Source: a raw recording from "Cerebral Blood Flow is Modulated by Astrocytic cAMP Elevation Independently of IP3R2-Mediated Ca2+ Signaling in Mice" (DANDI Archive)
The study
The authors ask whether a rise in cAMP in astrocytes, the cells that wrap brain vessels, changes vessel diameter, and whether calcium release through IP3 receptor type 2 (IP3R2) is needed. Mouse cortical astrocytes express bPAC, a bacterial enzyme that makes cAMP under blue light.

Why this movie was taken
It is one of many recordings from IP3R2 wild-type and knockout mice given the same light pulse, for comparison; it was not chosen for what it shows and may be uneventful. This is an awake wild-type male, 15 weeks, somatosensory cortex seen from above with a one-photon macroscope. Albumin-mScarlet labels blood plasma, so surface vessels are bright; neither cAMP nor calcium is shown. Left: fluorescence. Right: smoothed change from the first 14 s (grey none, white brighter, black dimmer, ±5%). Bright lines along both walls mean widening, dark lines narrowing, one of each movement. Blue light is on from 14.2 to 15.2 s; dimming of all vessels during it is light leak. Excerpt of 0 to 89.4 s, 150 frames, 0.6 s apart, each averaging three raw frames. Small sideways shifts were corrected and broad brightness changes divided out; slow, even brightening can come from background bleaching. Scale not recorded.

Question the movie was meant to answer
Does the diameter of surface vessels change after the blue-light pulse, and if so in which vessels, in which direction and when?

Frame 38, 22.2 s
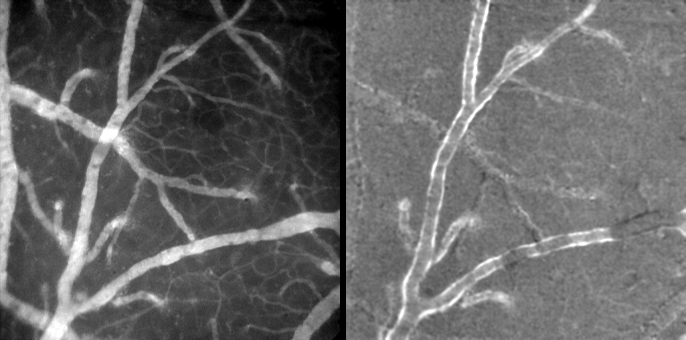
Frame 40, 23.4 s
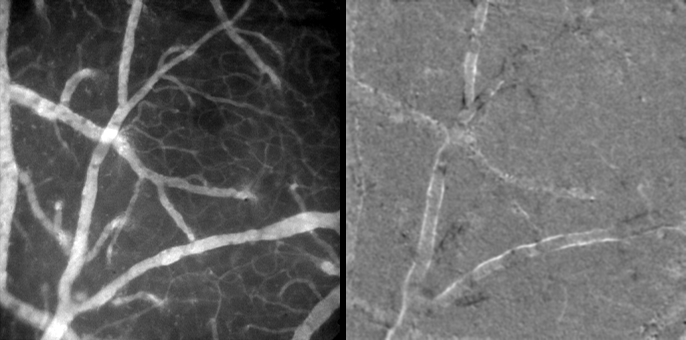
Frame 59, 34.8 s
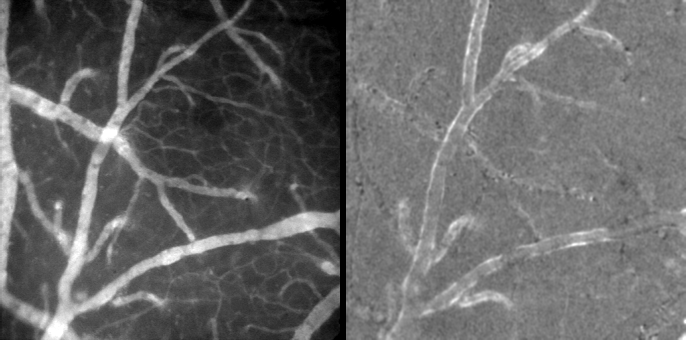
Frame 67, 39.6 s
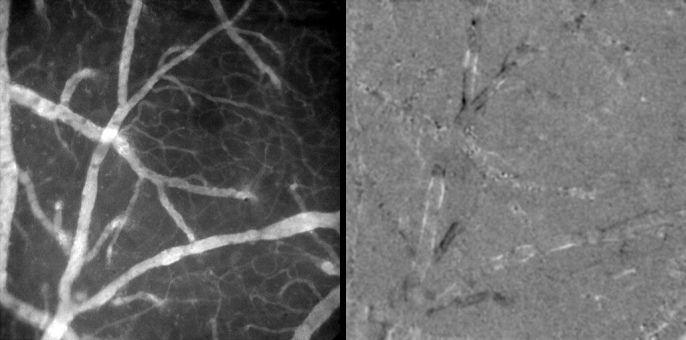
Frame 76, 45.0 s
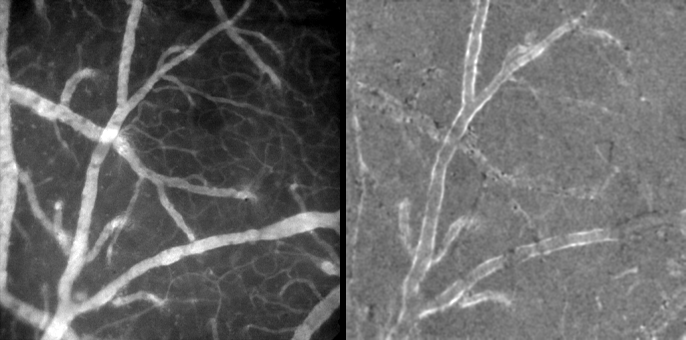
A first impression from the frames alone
The vein may fill locally at the crossing when the artery constricts. Seen: the vein beside the crossing forms a bright patch mainly when the neighbouring artery is narrow (20.4, 23.4, 25.2, 67.2, 79.2, 84.0 s), and the patch is weaker or absent when the artery is wide (34.8, 35.4, 75.0, 76.2 s). Known: where artery and vein cross they can share an outer sheath, and an artery can indent a vein. Inference: arterial dilation may press on the vein and constriction may release it, so fast arterial swings could gate venous outflow. The notes call the vein quiet, but they judge its width, not lumen brightness at the crossing. Dividing out broad brightness changes, or the artery's red cells absorbing light over the vein, could give the same antiphase.

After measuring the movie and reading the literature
Vein brightening at the crossing mostly a processing artefact
A vein seemed to brighten where it crosses an artery whenever the artery narrowed, but the surrounding tissue does the same, most likely because of how the movie's brightness was evened out, and what is left of the bright patch does not follow the artery's width.

What cannot be tested comes first: the unnormalised recording, the vein's cross-section under the artery and its flow are not available, so the cause of any brightness change here is inferred.

The first reader saw a bright patch where an oblique vein meets the arterial trunk and suggested that the artery squeezes the vein and releases it. The patch is there, a rise of 1 to 1.8%, and it runs opposite to artery width on fast swings (r -0.43). But so do 8 of 8 sites on the vein and 9 of 9 boxes of tissue away from large vessels, the nearby tissue most strongly. With local tissue subtracted, 0 of 8 sites stay significantly negative; the patch gives +0.013% per SD, CI -0.05 to +0.08, whichever background is used. An injected -0.1% per SD was found at 3 of 4 sites. Vein width beside the crossing does not change, while the artery changes 4.3% per SD.

Two measurements lean the other way. The box nearest the artery stays slightly negative (-0.034 to -0.075), and crossing-side sites minus controls give -0.041, CI -0.079 to +0.003. A weak local effect is not excluded.

The processing could have made the antiphase: broad brightness changes were divided out. A model using the measured artery changes reproduces the halo, but a purely geometric one yields only about half of it and fails at the patch. Real dimming of tissue may add to it. The one-photon view also sums overlapping vessels, so small focus shifts matter there. Averaging three frames is an unlikely source.

The apparent gating comes largely from a slow step that falls during a motion and focus event at 34.8 s, where two of the wide-artery frames lie. At the widest moment, 76.2 s, the patch minus tissue is 1.15%, as in narrow frames. Focus is only a candidate cause: correlation with sharpness drops from 0.63 to 0.44 after detrending, and only 1 of 4 sharpness dips is followed by a lasting fall.

Of four other movies with a testable crossing, two show a significant local excess, probably one field seen twice; the same mouse's other field does not, and the knockout shows the opposite. Thin vessels in a fifth movie dim along their length, with unclear timing. These deserve raw data but do not rescue this movie's finding.

The source paper could not be opened. The nearest work opened, on retinal crossings, finds veins narrowed but not compressed. For this one movie, I score the fast antiphase as an artefact and leave the slow patch unexplained.

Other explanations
Artery compresses vein and gates outflow: needs a crossing-local excess and a vein cross-section change. In the main movie the excess is not significant, width beside the crossing is unchanged and the largest dilation does not abolish the patch; but the nearest-wall box leans negative, and one other field (2 movies) shows a local excess. About 5% for this movie.
Real tissue or blood-wide dimming during dilation (more red cells absorbing): gives shared antiphase, and could supply the half of the halo that the geometric model misses; not separable without unnormalised data; not a crossing effect. About 15%.
Arterial red cells absorbing light over the vein: should darken the overlap on dilation, yet the crossing residual is weakly positive (r 0.26, p 0.049). About 3%.
Movement: explains the 34.8-35.4 s drop, not the smooth halo; artery signal and residual shift are nearly unrelated here (r 0.12, -0.08).

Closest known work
PMC10664725 (opened in passages), nearest: OCT of human retinal arteriovenous crossings; veins narrower at crossings, more so under larger arteries, lumen not compressed. Same: crossing geometry and compression idea. Differs: retina, static anatomy, no moment-to-moment artery width. Nothing is left as new from this movie.
PMC4923135 (opened in passages): removing a global signal forces spurious negative correlations in fMRI. Same: removing a shared average creates antiphase. Differs: regression in fMRI, not spatial division in vessel fluorescence.
PMC10487464 (opened in passages): arteriole diameter by albumin-mScarlet through thinned skull; no crossings in passages read.
PMC6187095 (abstract only): venous lumen often appears preserved at retinal crossings.
Searches for brain surface vein compression by dilating arteries gave no direct match.

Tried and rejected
Missing tests that cannot be run here: unnormalised raw data, vein cross-section on the overlap, venous flow. Run: unfiltered and five drift filters (patch residual r 0.04 to 0.13); light and motion frames excluded (patch +0.034, core -0.032); all background combinations; vein width, 4 sites; injection; blur-division models with measured and geometric artery changes, the second only half supporting; focus link to the slow patch, weaker than first thought; crossing-versus-control test in 5 movies, positive in two of probably one field; lag scan of dimming vessels elsewhere, not purely zero-lag.

